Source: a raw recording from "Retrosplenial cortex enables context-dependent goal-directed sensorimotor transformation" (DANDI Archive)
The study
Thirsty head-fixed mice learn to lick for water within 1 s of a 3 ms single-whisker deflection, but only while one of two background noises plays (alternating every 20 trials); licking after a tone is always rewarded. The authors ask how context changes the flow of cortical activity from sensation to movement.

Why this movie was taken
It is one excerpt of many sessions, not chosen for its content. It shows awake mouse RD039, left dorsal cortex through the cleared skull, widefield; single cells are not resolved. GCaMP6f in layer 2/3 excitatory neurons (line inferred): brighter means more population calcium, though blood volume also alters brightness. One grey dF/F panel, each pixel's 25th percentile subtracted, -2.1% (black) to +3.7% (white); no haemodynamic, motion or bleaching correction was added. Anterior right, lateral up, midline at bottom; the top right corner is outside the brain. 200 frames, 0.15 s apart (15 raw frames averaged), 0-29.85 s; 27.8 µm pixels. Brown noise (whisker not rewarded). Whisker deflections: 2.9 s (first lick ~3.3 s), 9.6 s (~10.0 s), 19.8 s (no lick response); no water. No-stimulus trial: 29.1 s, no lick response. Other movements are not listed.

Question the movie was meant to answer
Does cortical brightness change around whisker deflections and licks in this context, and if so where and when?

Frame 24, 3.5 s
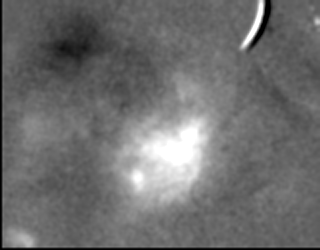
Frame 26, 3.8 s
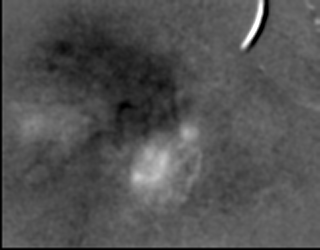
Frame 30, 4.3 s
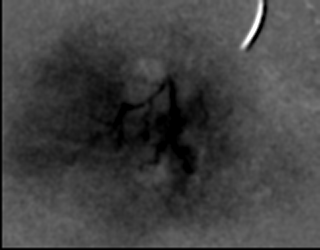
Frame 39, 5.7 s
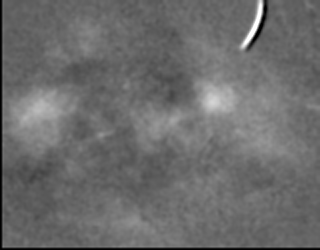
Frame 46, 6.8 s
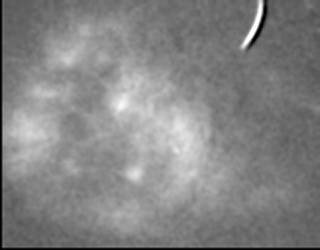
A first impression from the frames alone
The large arterial darkening follows lick trials but not equally strong spontaneous bursts. Seen: the dark tree appears about 0.5-1 s after the medial activity in both lick trials (3.9-5.4 s, 10.7-13.5 s). It is absent after the posterior-to-anterior burst at 26.7-27.2 s, when the same branches stay brighter than their surroundings through 28.9 s. The notes also record no darkening after the saturating lateral flare at 27.8 s. Established: haemoglobin absorbs this fluorescence, and movement and arousal dilate cortical arteries. Inference: peak local layer 2/3 calcium does not predict dilation here. Sustained medial firing, movement or neuromodulatory arousal may be required, or different neurons may drive the vessels.

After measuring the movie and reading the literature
Arteries darken after licks and some spontaneous bursts
In this movie the surface vessels of the mouse cortex darkened after both licking trials but not after equally widespread spontaneous activity, yet in other movies the same darkening followed 6 of 20 bursts outside lick trials, so a lick trial is not required, though every one of 8 lick trials was followed by it.

Two limits come first. Blood was not measured directly, and neither body movement nor licking outside trials was recorded in these files; movement is inferred from flicker at the skull edge.

Haemoglobin absorbs the imaging light, so a widening artery shows as a dark line. The first reader saw a dark arterial tree after both lick trials and none after large spontaneous waves. The observation holds: 2 of 2 lick trials and 0 of 6 spontaneous events give a clear drop in vessel contrast. A mask drawn on different frames keeps the order, though the first lick's lead shrinks to -0.36 against -0.24%. "Equally strong" is true for area, global brightness and the tissue beside the lateral trunk, but not for the medial focus, where no spontaneous event in this movie reached the lick range.

Across the five calcium movies (three mice), 8 of 8 lick trials and 6 of 25 other separated events were followed by a tree. The darkest, by eye, occurred in a mouse with no lick response. A lick trial is therefore not required. The GFP mouse, without a calcium sensor, darkens after 3 of 3 movement bouts, which supports blood as the source, although its vessel mask was faint.

What sets the darkening? It grows with medial activity (rho 0.76) and edge movement (0.68) across 33 events. Non-lick events weaker medially than any lick gave a tree in 2 of 18; stronger ones in 4 of 7. Movement alone is insufficient: 4 of 8 non-lick events with comparable edge movement gave a tree, and across movies movement predicts less well than medial peak (R2 0.26 v 0.51). A lick label still improves prediction (0.46 to 0.77), and its adjusted effect survives within-movie permutation (p = 0.0003, post hoc). I favour dilation after bouts combining movement with sustained medial activity (65%), with a possible added task or arousal drive. These causes remain inferred.

Could processing have made this? Averaging 15 frames and subtracting the 25th percentile cannot draw a branching transient, but clipping blunts the deepest dip, the missing haemodynamic correction mixes blood with calcium, and the excerpt leaves 2.1 s after the last flare. The 30 s excerpts were few and include only 8 lick trials.

The source paper does not report this in the text read. The nearest opened paper, PMC7556878, shows movement-evoked arterial dilation and its separation from pyramidal activity; fidget-driven haemodynamics are established. What remains new is a small, uncorrected comparison of lick trials with spontaneous bursts.

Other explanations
Not mutually exclusive.
1. Medial activity alone, with ordinary summation over time (about 40% as sufficient): best single predictor across movies; in the main movie no spontaneous event reached the lick range in the medial box, so that movie alone cannot exclude it. Against: 3 of 7 strong-medial non-lick events gave no tree, e.g. rec_16214720 20.25 s (medial sum 2.35, drop -0.36) v its lick at 24.3 s (1.47, -0.79).
2. Extra lick- or task-linked drive, arousal or neuromodulation (about 25% as a real added factor): 8 of 8 licks, residual lick coefficient. Against: trees without a lick trial; unlisted licks cannot be excluded; unmeasured body movement could produce the residual.
3. Other neurons, such as nNOS cells, control dilation: compatible, untestable here.
4. Image shift or focus as the tree: <5%; edge movement does coincide, but the tree has a symmetrical core and outlasts the event.
5. Dilation delayed beyond the clip: possible for 27.75 s only.
6. Calcium mismeasured: real caveat; the GFP mouse brightens by about 2.0-2.5% beside vessels around movement, so uncorrected 'activity' can include blood or movement.

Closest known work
Nearest: PMC7556878 (opened, passages): locomotion dilates cortical arteries in awake mice, muscimol blocks it, and changing pyramidal excitability changes neural activity without matching arterial change. Same: behaviour-linked dilation and partial dissociation from excitatory activity. Differs: locomotion and manipulations, two-photon diameters. Left as new: only the lick-trial v spontaneous comparison, uncorrected and observational.
PMC8802326 (opened, passages): fidgets and body motion drive much spontaneous haemodynamics; review.
PMC7758068 (opened, passages): arteriole dilation grows with whisking duration.
PMC12119086 (opened, passages): GFP fluorescence changes with behaviour through vessel occlusion; same optical cause, no arterial-tree comparison.
PMC6493772, PMC9049970 (abstracts only): task-related visual-cortex haemodynamics linked to engagement, reward, arousal; monkey and human.
PMC10592480 (abstract opening only): pan-cortical neuronal and haemodynamic imaging in awake mice.

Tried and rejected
Lick-only rule: rejected (6 of 25 non-lick events give a tree). My own first reading, that movement rather than licking explains it: narrowed, because movement alone fails in 4 of 8 non-lick events and the lick label keeps predictive value. Lag models: movement gave the highest held-out r in 5 of 5 movies (0.35-0.72), but in rec_16214554 by 0.50 v 0.48, and calcium r was negative in two movies, so models fitted on such short excerpts are weak evidence. Unfiltered event list: neighbouring peaks shared one dip; replaced. Whisker-S1 signal: weaker predictor (rho 0.40). Image shift: rejected. GFP mask faint, not pooled.

